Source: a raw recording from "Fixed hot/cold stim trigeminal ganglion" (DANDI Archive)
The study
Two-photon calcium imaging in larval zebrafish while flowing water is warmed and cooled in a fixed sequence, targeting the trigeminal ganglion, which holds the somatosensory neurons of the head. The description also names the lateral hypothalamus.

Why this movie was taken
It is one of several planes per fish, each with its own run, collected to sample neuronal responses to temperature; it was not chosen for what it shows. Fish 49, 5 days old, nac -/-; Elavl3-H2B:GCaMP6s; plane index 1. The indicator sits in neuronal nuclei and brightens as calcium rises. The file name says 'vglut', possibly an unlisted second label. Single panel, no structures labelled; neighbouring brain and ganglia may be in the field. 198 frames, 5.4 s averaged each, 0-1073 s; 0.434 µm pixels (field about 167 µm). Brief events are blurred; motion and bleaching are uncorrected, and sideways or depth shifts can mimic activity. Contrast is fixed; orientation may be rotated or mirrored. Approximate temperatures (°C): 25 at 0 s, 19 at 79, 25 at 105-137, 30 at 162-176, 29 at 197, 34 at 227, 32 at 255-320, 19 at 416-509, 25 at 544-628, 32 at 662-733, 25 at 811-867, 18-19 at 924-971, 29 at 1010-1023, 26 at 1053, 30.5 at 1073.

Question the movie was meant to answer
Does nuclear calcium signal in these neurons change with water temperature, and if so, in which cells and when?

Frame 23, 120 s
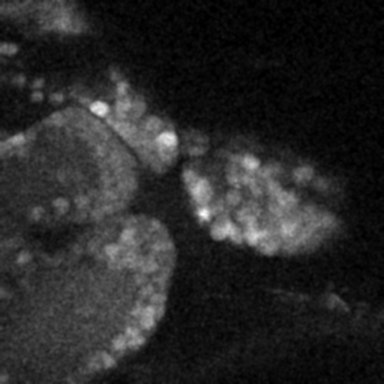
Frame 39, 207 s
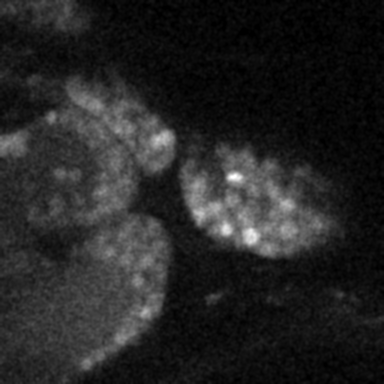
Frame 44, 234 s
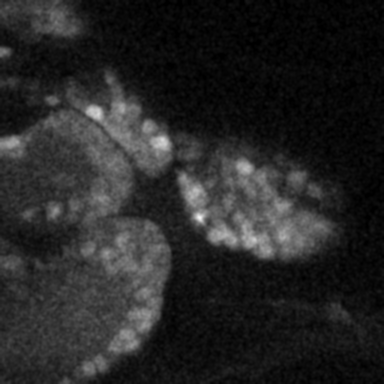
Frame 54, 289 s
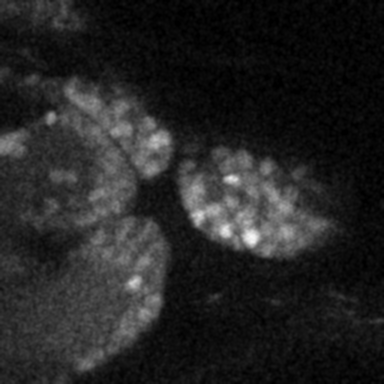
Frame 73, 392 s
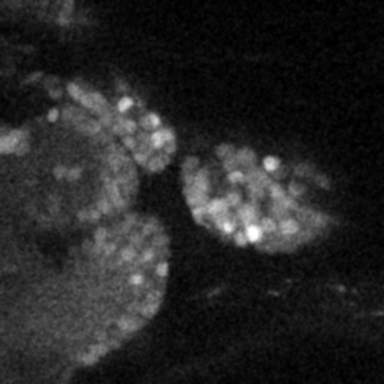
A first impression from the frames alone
The adapting cold-linked neuron seems to have history-dependent gain: similar coolings to about 19 °C give a weak response first and a strong one later. Seen: the nucleus rises only about 40% in the first 25 to 19 °C cooling (76-82 s). It is intense at 414-425 s after the long cooling from 32 °C, and intense again at 915-931 s in a final cooling from 25 to about 18-19 °C. It also rises in the 32 to 25 °C cooling (812-828 s). Each strong response fades while the water is still cold. Inference: the cell reports falling temperature relative to an adapted set point, and earlier warmth or a recent cooling step raises its gain. Adapting cold afferents are known in other animals. The unequal responses to nearly the same end temperature are the part worth testing. The last cooling reached a slightly lower temperature and may have differed in rate, and drift could alter the first amplitude.

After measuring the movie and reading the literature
One fish cold neuron answers later cooling harder
In one recording, one head sensory neuron of a young zebrafish brightened several times more when water was cooled from about 25 to 19 °C late on, after a warm spell and earlier coolings, than in an almost identical cooling near the start; why is untested.

The decisive test, repeated identical coolings with and without prior warmth, is not in these data, and the pattern is not established as a repeat in other recordings: only 2 of 9 focus-checked cold cells elsewhere gave a last response more than twice the first, and 4 of 9 gave an equal or smaller one. What follows concerns one neuron in one run.

The neuron lies on the outer rim of the trigeminal ganglion and behaves like an adapting cold receptor. It brightens while water cools, peaks near 19 °C and fades nearly to rest while the water is still 18.5 °C. The first cooling, to 19.3 °C, raised it from 0.26 to 0.37; the last, from 24.6 to 18.7 °C, raised it to at least 0.78, where the display clips. The ramps differ by under 2% in rate. The traces are already apart at 23 °C (0.28 versus 0.43) and at 20 °C (0.35 versus 0.66), so the slightly lower final temperature is irrelevant. The rise per degree is about 3.5 times larger.

Processing is an unlikely source. Five-second averaging blurs both ramps alike, gamma was inverted, clipping shrinks the difference, the whole run is present, surrounding tissue correlates at 0.97 between the two coolings, and resting brightness did not change.

The cause is open. The last cooling followed within a minute a 32 to 25.6 °C fall that had itself excited the cell, and the cell was still 38% above rest. A neuron comparing the water with a slowly adapting reference would therefore respond unequally. Such a model predicts the first peak fairly well even when held out (0.45 versus 0.37) but falls short of the last (0.58 versus at least 0.79). A gain that follows recent warmth fits better; so does simply turning down the first trial, and fitted parameters sit at their limits. The second and third coolings are similar at matched temperatures, which argues against steady sensitization but not against a depressed first trial. Chance variation and indicator nonlinearity remain. The same cell could not be proven in the next plane, where the nearest candidates gave weak last responses.

History dependence in adapting cold receptors is known: desensitizing TRPM8 models of mouse cold endings show adaptation and hysteresis, and some mouse cold fibres vary on repetition. I found no paper for this dataset and no report of this in zebrafish trigeminal neurons. This is a sound measurement of an ordinary kind of behaviour; a true gain change is possible but unproven.

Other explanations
1. Ordinary set-point adaptation, no gain change (0.35). For: cell responds to 32-25 cooling and adapts; held-out first peak 0.45 vs 0.37. Against: last peak predicted 0.58-0.60 vs ≥0.79.
2. Chance trial-to-trial variability of one cell (0.25). For: one trial of each kind; 4 of 9 focus-checked cells elsewhere show equal or reversed order; two nearby nuclei fire transients only in the last cooling (frame 171), a possible extra event at that time. Against: separation is smooth over the whole ramp and the long cooling is also strong.
3. Trial order or sensitization (0.15). For: first-trial gain fits equally well. Against: at matched temperature the second and third coolings are alike (22 °C 0.54/0.57, 21 °C 0.63/0.54), so no progressive growth; a depressed first trial remains possible.
4. Indicator nonlinearity from raised calcium before the last ramp (0.1 as sole cause). For: pre-level 0.36 vs 0.26. Against: free exponent still predicts last 0.57-0.67.
5. Depth drift, bleaching, saturation, averaging (0.03). Against: surround correlation 0.97, equal resting level, neighbours stable; clipping only shrinks the difference.
6. Rate or minimum temperature (0.02). Against: rates within 2%, traces apart from 23 °C down. Rivals can act together.

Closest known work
PMC4591370 (opened, passages), nearest paper opened: model of mouse corneal cold nerve terminals in which calcium-dependent TRPM8 desensitization gives transient cooling responses, adaptation and hysteresis. Same: an adapting, history-dependent cold response in trigeminal neurons. Differs: mouse, hysteresis around a cold pulse, not two matched ramps many minutes apart. What is left as new: only the example in a larval zebrafish ganglion cell.
PMC5492152 (opened, passages): mouse cold fibres; C-fibre cold responses are reported as reproducible, A-fibre responses highly variable when repeated every 3-5 min. Supports the variability rival; no prior-warm test found in the passages read.
PMC7468449 (opened, passages): review of cold channels; cites Brenner 2014, whose title states a dynamic set point for thermal adaptation. That paper, PMC4197096, was not available and its content is unread.
PMC12151342 (opened, passages): larval zebrafish thermosensory-motor integration; nothing on trigeminal cold adaptation in the passages read.

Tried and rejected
Absolute temperature (R2 0.47), pure cooling rate (0.65) and rate times cold (0.75; first peak predicted 0.57) fit worse, though pure rate does predict the first (0.40) and 32-25 (0.43) peaks. Two-time-constant set point did not remove the mismatch. Drift toward plane 0: main-movie warm-drift frames resemble plane 0 (0.91), but all three cold windows sit at 0.78-0.79. Following the cell into plane 0: nearest candidates give first/long/last 0.19/1.75/0.47 and 0.36/3.96/0.35, so the strong last response did not repeat in a proven same cell. Held-out prediction depends on the model: 0.45 or 0.69 versus 0.37 observed. My earlier statement that about half of comparable cells repeat the pattern is withdrawn: it fell from 10 of 23 to 2 of 9 after a focus check.

